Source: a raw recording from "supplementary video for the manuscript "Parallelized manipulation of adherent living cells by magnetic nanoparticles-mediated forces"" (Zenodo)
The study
The authors load cells with magnetic nanoparticles by endocytosis, plate them on an array of magnetisable micropillars, and film them in a magnetic field. The videos cover several cell types (HeLa, SH-SY5Y, mouse cortical neurons, PC12); the movies are example fields chosen by the authors, with no nanoparticle-free control movie.

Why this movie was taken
It is one of two PC12 videos (S10, S11). Rat PC12 cells, differentiated for 5 days with NGF, sit on poly-D-lysine-coated PDMS. Grey is transmitted light; red is rhodamine on the iron-oxide nanoparticles (uncalibrated brightness). Single view: the black corner blocks are parts of four opaque nickel-iron pillars, 100 µm wide. A 100 mT field along the image's vertical axis is on throughout; pillar top and bottom edges are the magnetic poles, with steep gradients within tens of µm. 37 °C, 5% CO2, about 0.53 µm per pixel. 145 frames, 5 min apart, cover 0 to 12 h of a 22 h experiment. The first frame is brighter in the source; red fringes on pillars may not be cell signal. Made from a compressed overlay, with labels cropped or covered by flat boxes.

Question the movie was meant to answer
How, if at all, do the nanoparticle signal, cell bodies and processes change in position or shape relative to the pillar poles over time?

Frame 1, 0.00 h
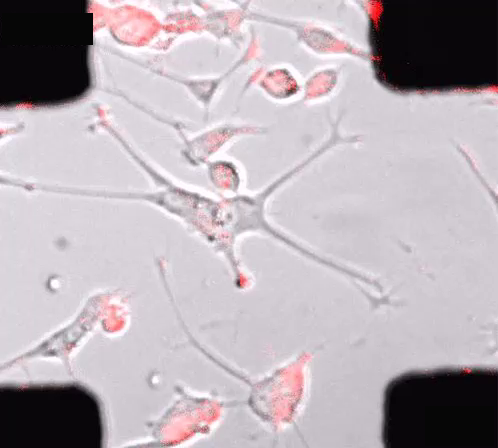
NGF-differentiated PC12 cells behave like sympathetic neurons: signalling through the TrkA receptor makes them extend microtubule-filled neurites, led by actin-rich growth cones that pull against the poly-D-lysine. Here they also carry iron oxide taken up by endocytosis, so the rhodamine signal probably marks endosomes and lysosomes, which dynein and kinesin normally move along microtubules. Near the pillar poles, the field gradient should pull these organelles toward the metal. The experiment asks whether that pull can shift the cargo against the motors and crowded cytoplasm, and whether it deforms or guides cell bodies and neurites.

The cells are already differentiated and attached. In the centre, one multipolar cell, or two abutting ones, sends long neurites in several directions, some ending in splayed, branched tips like growth cones, with no common orientation toward the poles. Loading is uneven: several somata carry strong signal while the central one is sparsely speckled. Particles are already polarised, filling one side of the lower cells and collecting at the tips of a short central process and of a neurite reaching toward the upper-left pillar. These accumulations do not all face the nearest pole, so ordinary trafficking could explain them as well as magnetic force. A few compact, phase-bright cells are rounded and probably weakly attached.

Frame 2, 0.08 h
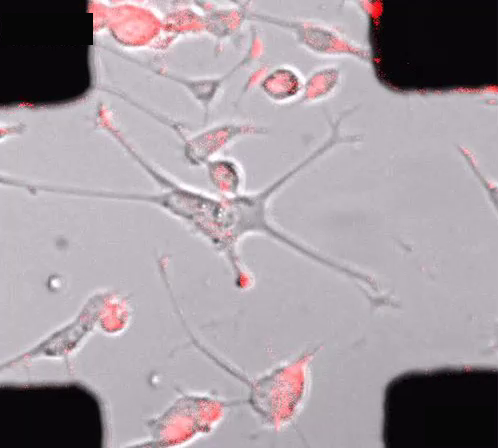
The growth cones are remodelling within minutes while the cells keep their overall layout. At the neurite ending near the upper-left pillar, the small side branch seen at the start is no longer distinct and has probably been withdrawn or folded into the main tip, as happens when actin protrusions lose adhesion or are pulled back by actomyosin. The tip itself has not clearly moved closer to the metal.

Rhodamine signal now also extends along the shaft behind that tip. Loaded endosomes may be travelling along its microtubules, in a direction one interval cannot settle, though the brighter first frame could have hidden weak signal there. A net pull toward the pole would not by itself spread cargo back along the shaft.

Elsewhere, somata and the heavily loaded one-sided clusters stay in place, including the rounded, particle-filled end of the lower-left cell. Five minutes of field therefore produce no evident shift of bodies or cargo toward the poles.

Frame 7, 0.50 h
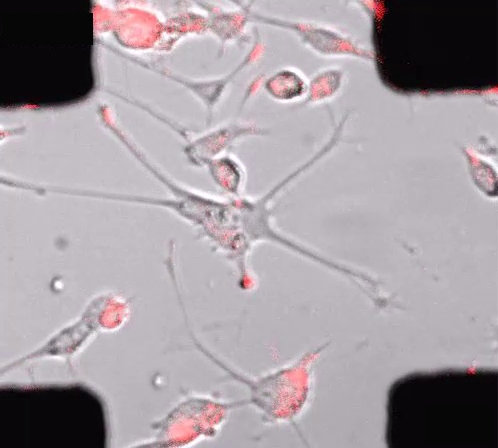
The cells are redistributing their own bodies and processes, probably through microtubule extension and actomyosin contraction, while most of the iron-loaded cargo stays put. At the right edge, a soma has moved up behind its particle-bearing leading tip, giving a shorter, plumper cell. The tip hardly advances, so this looks like soma translocation or process shortening. It brings the body closer to the upper-right pillar's lower pole, but one cell cannot separate magnetic pull from normal motility.

In the central cells, the left soma shifts toward its partner as its long left neurite lengthens behind it. Granular cytoplasm moves into the base of the short central process, which shortens while its loaded tip barely moves. One branch of the upper-right growth cone thins, probably from lost adhesion, whereas the lower cell's long neurite advances several micrometres away from the lower poles.

Tip signal near the upper-left pillar fluctuates without net approach, so the earlier suggestion of cargo travelling along its shaft is not supported.

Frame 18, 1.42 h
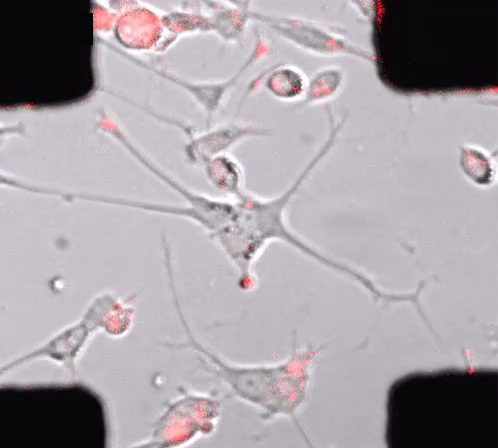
The central pair keeps growing by its own machinery. Its lower-right growth cone advances, then splits into two branches by about 1 h, and one branch later sends a thin extension toward the lower-right pillar. That neurite carries no detectable rhodamine, so actin and microtubule growth explain its course better than magnetic pull on cargo. The somata shift in the same direction, probably under tension from this neurite, and more cytoplasm enters the short central process while its loaded tip stays anchored.

In the lower cell, cytoplasm spreads into the base of the long neurite, whose shaft sprouts collateral branches, while the thin link to its left neighbour is lost. Its cargo changes from a dense side crescent to scattered patches plus a cluster at the upper corner, which suggests organelle rearrangement without clear pole-directed drift. Displayed rhodamine has meanwhile roughly halved across the field, pillar fringes included, so bleaching or a change in detection probably adds to this apparent dispersal.

The right-edge cell absorbs its loaded tip and rounds, probably losing adhesion. Cargo near the upper-left pillar sits slightly farther from the metal.

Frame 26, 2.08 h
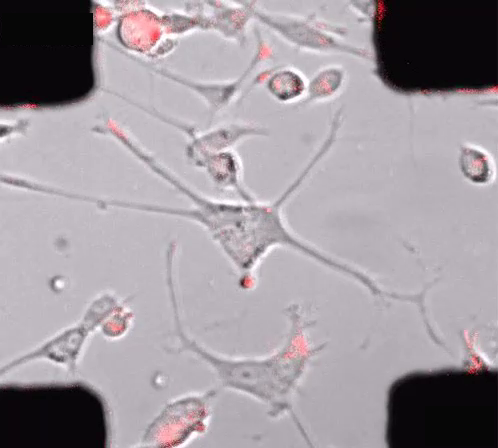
The lower cell is building a second protrusion, and its cargo is moving with it. Its upper corner pushes out into a tapered process with a splayed, growth-cone-like tip, while the patches scattered through the soma fade and the remaining signal lies mainly at the process base. Rhodamine is still falling across the whole field, so the soma's loss need not be export. The process points away from the lower poles, so cytoplasmic flow or motor transport behind actin-driven growth fits better than magnetic pull. The cell's older neurite advances no further: its fine tip withdraws several micrometres after about 1.8 h and blunts, with faint rhodamine there.

In the central pair, an unlabelled swelling on the left neurite travels somaward at roughly 0.4 µm/min, faster than the soma shifts, probably as a moving varicosity. The label-free lower-right branch lengthens toward its pillar, whereas the short process's loaded tip stays fixed.

Rhodamine increases against the lower-right pillar's upper pole as a loaded cell becomes visible there. Magnetic capture is possible, but arrival of that cell could also explain it. Near the upper-left pillar, cargo stretches back along the neurite without approaching the metal.

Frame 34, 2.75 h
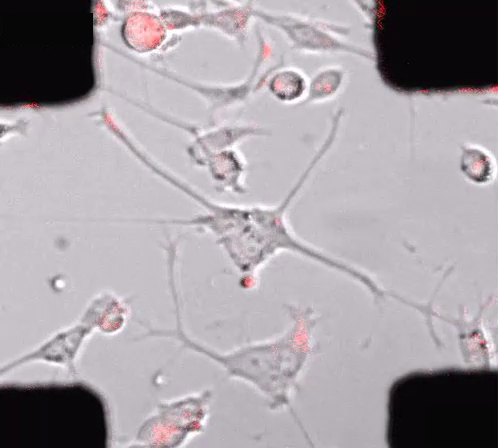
The central pair dismantles its long left neurite. The swollen end starts toward the soma slowly, then from about 2.17 h runs in at roughly 2.5 to 5 µm/min and merges with the cell body by 2.67 h. It sweeps up the smaller swelling ahead of it and leaves a thin, taut strand on a straighter path. This resembles a retraction bulb: adhesions release, actomyosin and perhaps dynein pull in the microtubule core, and a membrane tether stays anchored beyond the field. The neurite carries little or no rhodamine, so magnetic pull is an unlikely cause. The varicosity I described may have been carried by a shaft already shortening.

The small cell above loses its contact with the soma and withdraws its process after 2.5 h. The lower cell extends a collateral branch.

The loaded cell at the lower-right pillar moves away from the pole, sending up processes that meet or overlap the central neurite's branches, which argues against firm magnetic capture. The loaded upper-left tip advances a few micrometres early, then stalls.

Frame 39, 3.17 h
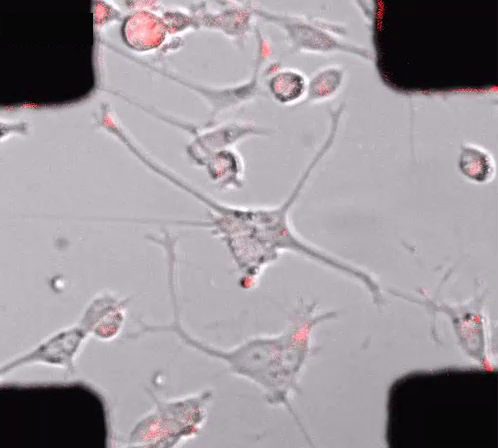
The central pair now hauls itself toward its lower-right neurite. With the long left neurite gone, the soma's left cone is absorbed and its body shifts several micrometres, probably because tension is no longer balanced. A rhodamine speck moves with it to that neurite's base, while the short process's loaded tip stays fixed and its neck thins, so that cargo remains tethered.

The neurite's thick shaft ends bluntly, with only a faint gap or link to the thin branched strand beyond. The strand runs into the loaded cell and gains a rhodamine spot at 3.17 h, so at least part of what I called the central neurite's branches may belong to that cell.

As this cell moves farther from the pole, rhodamine builds from about 2.9 h at its rear, against the metal. Magnetic trapping of cargo in a trailing tail is plausible, but a loaded neighbour or ordinary rear adhesion could look the same.

The lower cell extends a side branch; its cargo stays at the process base. Upper-left tip cargo compacts without clear approach.

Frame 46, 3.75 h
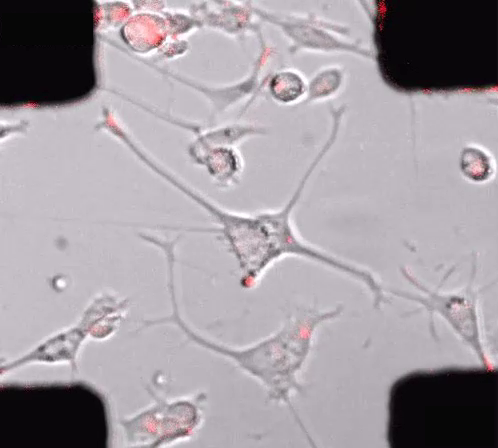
The central pair is consolidating its soma and rebalancing tension among its remaining neurites. The ragged body becomes compact and smooth-edged, and its left margin moves several micrometres toward the lower-right neurite. The short process's neck is absorbed while its loaded tip stays put, so the soma comes to the cargo. The upper-left neurite straightens as if pulled taut from its base. Its tip makes no net approach to the pillar, while rhodamine spreads a few micrometres back along the shaft, the reverse of what pole-directed pull predicts.

The loaded cell at the lower-right pillar polarises away from the metal. Its soma advances and its rear draws out into a taper, with rhodamine still at the pole. Meanwhile a fine leading process lengthens upward carrying signal, so some cargo moves away from the pole. Magnetic retention at the tail remains possible, but tail adhesion would stretch the cell similarly.

Near the upper rounded cell, a thin process appears from about 3.5 h, spanning toward the small cell; its origin is unclear.

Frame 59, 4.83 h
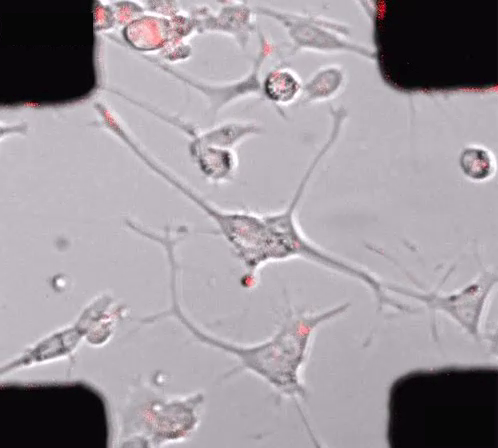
The loaded cell at the lower-right pillar frees its tail from the pole. Signal there fades by about 4.1 h, and the rear shortens as the soma broadens away from the metal. Its fine upward process meanwhile lengthens, with faint rhodamine farther out. Any magnetic hold was therefore temporary or too weak to keep the tail, although some cargo may have left the field at the edge.

A small bead runs somaward along the central pair's old tether from about 4.3 h, at first near 1.4 µm/min and later about 0.4 µm/min. The faint strand can still be made out beyond it, so the bead probably travels as a swelling or membrane remnant on a tether that remains anchored, rather than as its released end. The soma draws up and elongates along the axis of its main neurites, so the short process's neck reappears below it while the loaded tip stays fixed. A new branch grows from the lower-right neurite.

The upper-left growth cone sends a thin tip several micrometres toward the pillar, but its cargo lags behind, which fits actin-led exploration better than cargo-led pulling. The upper rounded cell's thin process is gone by about 4.2 h.

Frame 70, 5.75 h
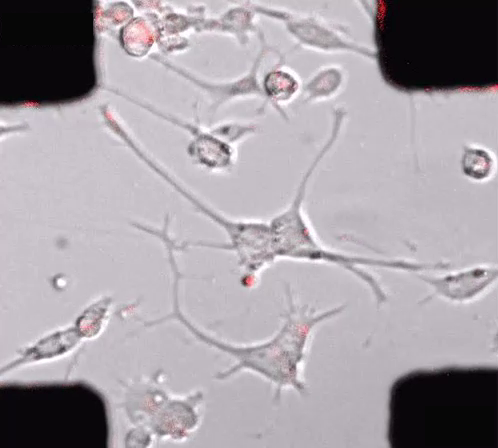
The central body now resolves as two abutting cells: a cleft deepens between them as each is pulled by its own neurites, so I favour two cells over one multipolar cell. Their lower-right neurite separates into two arms almost back to the soma. One arm straightens toward the loaded cell while dark granular cytoplasm enters its base. This probably reflects tension unzipping bundled processes, along with renewed extension.

The thin strand still runs from the left cell past the lower cell's collateral and on toward the edge of the field, so the left cell keeps a distant anchor or contact. The lower cell loses its long downward process by 5.00 h, leaving a bead and then short spikes, as in rapid retraction. It later fans out fine protrusions around its stationary cargo.

Beside the upper rounded cell, rhodamine leaves a process by about 5.3 h as signal appears in the adjoining soma, suggesting retrograde transport. The lower-left cell pulls away from a loaded fragment. The upper-left tip withdraws several micrometres from its pole, though its cargo stays in place, while an unlabelled process grows away from the upper-right pole. None of this favours sustained magnetic guidance.

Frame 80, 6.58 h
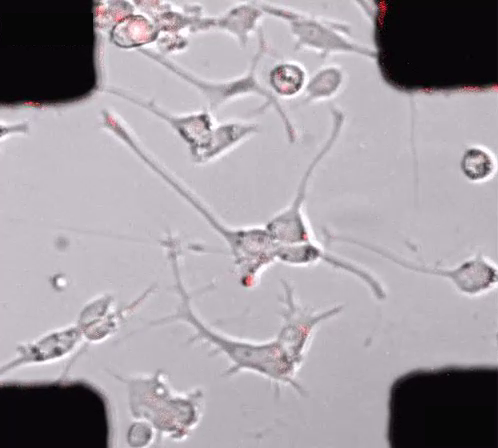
The central cells abandon one of their two lower-right arms. The straighter arm holds until about 6.2 h, shortens to a stub by 6.42 h and is absorbed by 6.58 h, probably through lost adhesion and actomyosin contraction. Its granular cytoplasm pools in a lens-shaped body under the right cell, possibly a third cell. This exposes a process reaching from the loaded lower-right cell to the pair's edge; its rhodamine fades as that soma rounds and moves away, with no return to the pole. On the opposite side, a swelling leaves the left cell's edge at about 6.2 h and travels outward along the strand at roughly 0.5 µm/min, possibly the end of another cell's process withdrawing from contact.

A process near the upper rounded cell grows about 12 µm away from the upper poles with cargo at its tip from 5.92 h, fitting motor-driven outward transport. The rounded cell tethered to the upper-left pillar respreads and shifts about 14 µm toward it, so magnetic pull is possible, but traction along its process suffices. Cargo near that pole slips back only 2 to 3 µm.

The lower-left cell's "fragment" now lies along its extending process, so it was probably still attached or has been recaptured.

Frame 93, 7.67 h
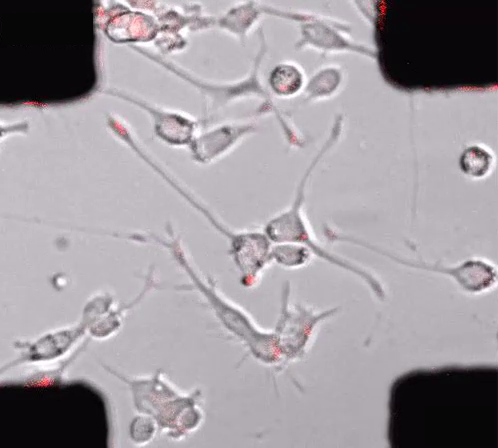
The lower cell hauls its body into its long neurite. The curved shaft straightens and thickens as dense cytoplasm enters it, probably under traction from the tip plus actomyosin pushing from behind. The thinner right portion, still spiky, now resembles a second, abutting cell. Most cargo stays at their junction, but faint rhodamine appears near the advancing cell's tip by about 7.17 h and strengthens, suggesting outward transport of a subset, away from the lower poles.

The swelling on the central strand passes this tip and continues outward at roughly 0.5 µm/min while the left central cell compacts. The strand beyond it runs on to the left and grows more distinct.

The cell tethered to the upper-left pillar separates from its partner and moves about 12 µm along its process, fitting traction, while nearby tip cargo slips several micrometres back from the pole. Rhodamine builds at the lower-left pillar's upper pole beside a newly visible process or cell; magnetic capture or simple arrival could explain it.

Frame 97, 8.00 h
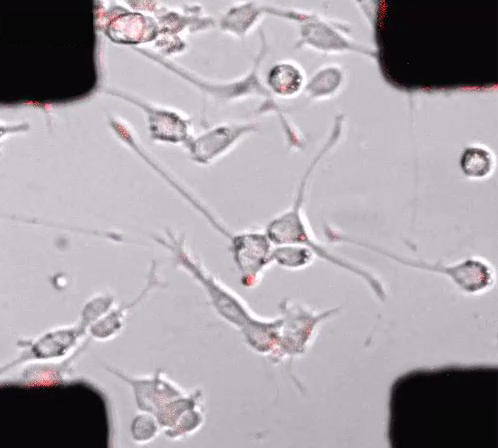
The lower cell is now shortening from both ends rather than simply hauling itself forward. Its rear body moves up several micrometres behind the thick shaft, while the loaded tip slips back toward the soma and splays into thin fingers. This probably means that actomyosin contraction is outpacing the tip's adhesions. Tip cargo retreats with it, and junction cargo moves up with the bodies, leaving a little at the trailing edge. The thin bridge to the left neighbour is withdrawn by about 7.9 h. The spiky partner's upright process persists until then but has collapsed by 8.00 h, leaving a stub.

The swelling on the central strand keeps moving outward at about 0.5 µm/min, even as this tip retreats.

The cell tethered to the upper-left pillar advances several more micrometres, though nearby tip cargo again slips slightly away from the pole. At the lower-left pillar, rhodamine now sits within a rounded body emerging beyond the metal's edge, favouring a loaded cell over free particle build-up; magnetic attraction of that cell remains possible.

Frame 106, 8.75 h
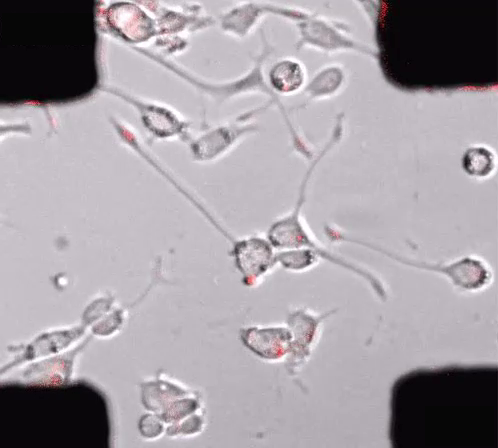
The lower cell loses its grip and collapses its long neurite. The splayed tip slips slowly at first, then its cargo accelerates after about 8.17 h from roughly 0.2 to nearly 3 µm/min, and the tip is absorbed by 8.67 h, leaving a compact body beside its partner. Failing adhesions under actomyosin tension fit this runaway. Tip cargo is swept in as signal strengthens near the junction; the rear body stays put, so whole-cell magnetic capture is not supported.

The strand's swelling speeds up to about 2 to 2.5 µm/min after 8.25 h and leaves the field, with no clear strand behind it. It was probably the retracting end of an off-field cell's process; a shared contact may have broken.

The loaded cell at the lower-left pillar spreads away from its pole, though cargo remains near the metal. The upper process carries its cargo about 5 µm farther from the upper poles, its tip reaching the central neurite. The tethered upper-left cell still advances toward its pillar while neighbouring tip cargo slips back.

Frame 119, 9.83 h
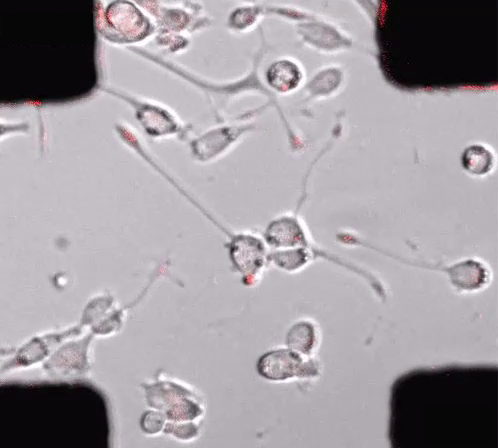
The lower pair completes its retreat by rounding up, probably as remaining adhesions fail and cortical actomyosin tension takes over. The partner loses its spikes within about 20 min and becomes smooth. The compact body shifts downward, fastest early on, and its bright junctional cargo spreads or dims. This is the first clear displacement of these bodies toward the lower poles, but the cargo does not collect on that side, so recoil explains it as well as magnetic force.

The central right cells drain cytoplasm from both neurites into rounder somata. The upper shaft becomes thin, kinked and beaded with its tip still in place, suggesting lost tension. The loaded right-hand cell withdraws its tip by roughly 8 µm, compacting the cargo there. The upper process pulls back from the central neurite, so that contact was transient.

At the lower-left pillar, the loaded cell leaves its pole and signal near the metal fades, arguing against lasting capture. Rhodamine strengthens in the neighbouring growth cone, away from the metal, while a loaded process lengthens downward from the upper-left pole.

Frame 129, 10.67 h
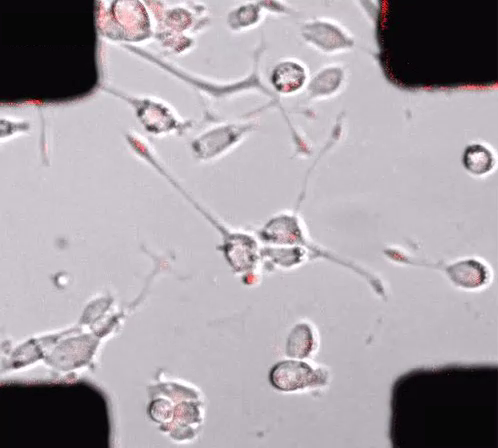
The loaded right-hand cell keeps dismantling its process, which halves in length as the cargo-filled tip travels toward the soma, faster in the first 10 to 15 min and slower afterward. The soma barely moves, so weakening tip adhesion with actomyosin contraction, dragging cargo inward, probably explains it. This path runs mainly across the field and toward no nearby pole.

The left central cell shortens its upper-left neurite from the tip. Loaded cargo slips farther from the pillar, while the soma shifts slightly toward that neurite and parts from its neighbours, probably under its tension. The loaded knob below stays anchored. In the thin upper neurite, rhodamine shows at the distal swelling by about 10.4 h, then weakens; outward transport is possible, but all rhodamine, even the pillar fringe, steps up at 10.00 h, so cargo already there may only have become detectable.

The lower body drifts steadily down and rightward without pole-facing cargo. A faint rhodamine patch beside its partner persists. It lies within a few micrometres of one seen there in the first two hours, so it may be old substrate-bound residue rather than newly shed cargo.

The process below the upper-left pole lengthens away from the metal, its cargo lying mainly near the tip, opposite to simple magnetic pull.

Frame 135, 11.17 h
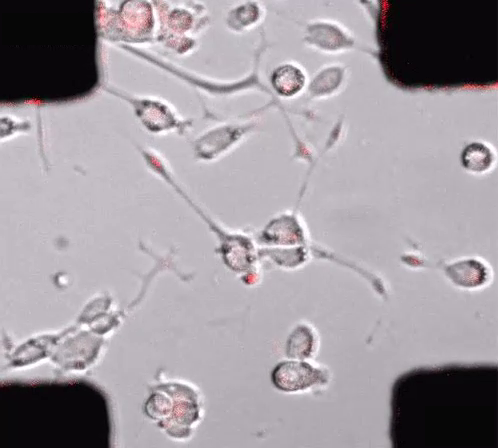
The left central cell now withdraws its upper-left neurite steadily. After a slow first 5 to 10 min, the swollen tip and its cargo travel together roughly 12 to 13 µm toward the soma, leaving a faint thread that may be a retraction fibre. The soma and anchored knob scarcely move, so distal adhesions are probably yielding to contraction along the shaft, carrying cargo away from the nearby pole.

The loaded right-hand cell shortens its process similarly, at roughly 0.3 µm/min, and the link to its soma becomes hard to see.

The process below the upper-left pillar extends a few micrometres, but its tip rhodamine gradually fades while faint signal lies along the shaft. Partial retrograde transport could explain this; the cargo concentration noted earlier was temporary.

The lower-left growth cone fans out longer branches around diffuse cargo, suggesting active exploration. The loaded upper process meets or overlaps the thin central neurite again. The lower pair's drift has nearly stopped, favouring spent recoil over sustained magnetic pull.

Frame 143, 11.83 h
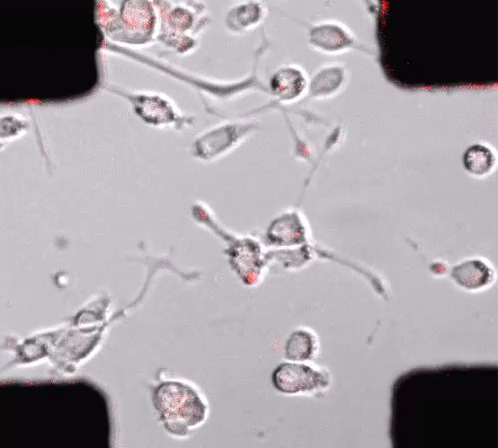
The left central cell nearly finishes withdrawing its upper-left neurite, which falls to just over a third of its length. The swollen tip retreats steadily, then runs in fastest between about 11.58 and 11.75 h before pausing. Its cargo rides inside throughout, away from the nearby pole. Such uneven movement suggests adhesions yielding in turn to actomyosin tension. Meanwhile the soma spreads down onto its loaded knob and absorbs the neck: again the body comes to stationary cargo.

The right-hand cell's loaded tip also continues somaward, compacting into a bead and leaving a thin thread, while its soma barely moves. The lower-left growth cone keeps its branches but loses most of its rhodamine, perhaps by retrograde transport or thinning; its diffuse cargo was not needed for them to persist.

Inside the rounded upper cell, rhodamine brightens, then shifts from one side to the other, which could be cell rotation or a focus change. The bottom cluster compacts after 11.58 h, its separate outlines merging. Over 12 h, cargo has mostly followed cell movements, without lasting pole-directed migration.

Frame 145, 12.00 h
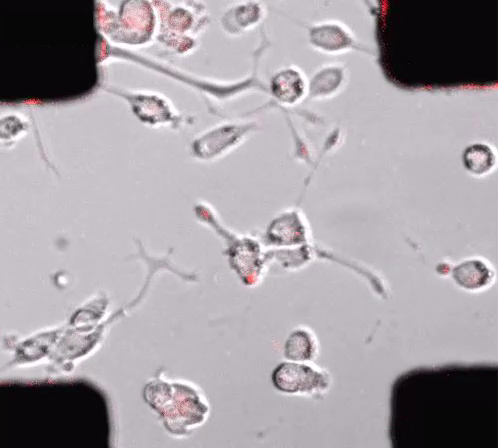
The retracting neurites are now shortening slowly and at different rates. The left central cell's loaded tip creeps only 1 to 2 µm inward after its fast run, suggesting that the adhesions still holding it have slowed contraction. The right-hand cell's cargo bead keeps closing on a nearly stationary soma at roughly 0.25 µm/min.

Elsewhere protrusions persist or grow: the process below the upper-left pillar keeps extending away from the pole with little signal at its tip, and the lower-left growth cone holds its branches despite having little cargo, so actin dynamics probably suffice.

In the bottom cluster, one rounded cell bulges out again, so the merging I described was temporary overlap or compaction. Rhodamine strengthens at the upper-left pillar's side edge, where the thick neurite meets it. Local cargo arrival is possible, but this is not the pole face and fringe signal may contribute. The film therefore ends without evidence of sustained pole-directed movement.

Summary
NGF-differentiated PC12 cells hold neurites out by balancing microtubule support and growth-cone adhesion against actomyosin tension. Iron-loaded organelles, probably endosomes and lysosomes, occupy somata, shafts and tips. At 0 h the central cells carried several long neurites. The left one ran in at about 2.5 to 5 µm/min between 2.17 and 2.67 h, and the bodies then shifted toward their remaining processes. By 5.75 h the central mass resolved into two cells, and later three, while the lower cell still sent out branches. It pulled cytoplasm into its long neurite by 7.67 h, then lost that neurite by 8.67 h and rounded with its partner by 9.83 h. The loaded upper-left and right-hand neurites retracted mostly from 9.83 to 12.00 h, carrying cargo inward. Some cells kept growing: the lower-left growth cone branched and the process below the upper-left pillar lengthened. Overall, the field moved from extended neurites toward compact somata, probably because contraction outlasted adhesion.

Displayed rhodamine outside the pillars fell about sevenfold by roughly 6 h and stepped up abruptly at 10.00 h. Pillar fringes faded and stepped up too, so position is a safer guide to cargo than brightness.

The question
Bodies, processes and cargo all moved, but without lasting, consistent movement toward the poles. The upper-left tip cargo stayed within about 6 µm of its starting position until 6.6 h, with small excursions both ways, then slipped back about 16 µm by 9.83 h and was close to its soma at 12.00 h. The loaded lower-right cell left its pole after 2.75 h; signal lingering there faded by about 4.1 h. The cell tethered to the upper-left pillar did approach it by nearly 40 µm (5.75 to 9.83 h), and the lower pair shifted downward, but traction and recoil suffice to explain these. In one companion PC12 field of rounded cells, much of the cargo faces the pole, and thin processes reach the pillar in both companion fields, so an effect in other cells remains possible. Other workers detected alignment of particle-loaded PC12 neurites in a field gradient statistically, after days and against a control group (PMC9653228). The movie answers partly: it describes the movements, but without field-off or particle-free controls, and with cells hidden by pillars, weak or brief magnetic effects cannot be excluded.

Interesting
First, many neurites retract across the field, whatever their loading. This could reflect fading NGF support, light or iron stress, or poor adhesion. The trend is clear and its cause unknown; compare unloaded, field-off and infrequently illuminated cultures, with fresh NGF and a viability dye.

Second, retraction often starts slowly, then runs away: the lower cell's tip cargo sped up from roughly 0.2 to nearly 3 µm/min after 8.17 h. Adhesions may fail in sequence, each loss loading those left. I am moderately confident; image paxillin, tubulin and tension with faster sampling, and inhibit myosin II with a non-phototoxic blebbistatin derivative.

Third, the loaded knob below the left central cell stayed fixed within about a micrometre for 12 h until the soma absorbed its neck, whereas other loaded tips travelled with their neurites. Anchorage at the tip may thus decide whether cargo goes to the soma or the soma comes to it. The stationarity is clear, the mechanism a guess; cut the neck by laser, label adhesions and lysosomes, and switch the field off.

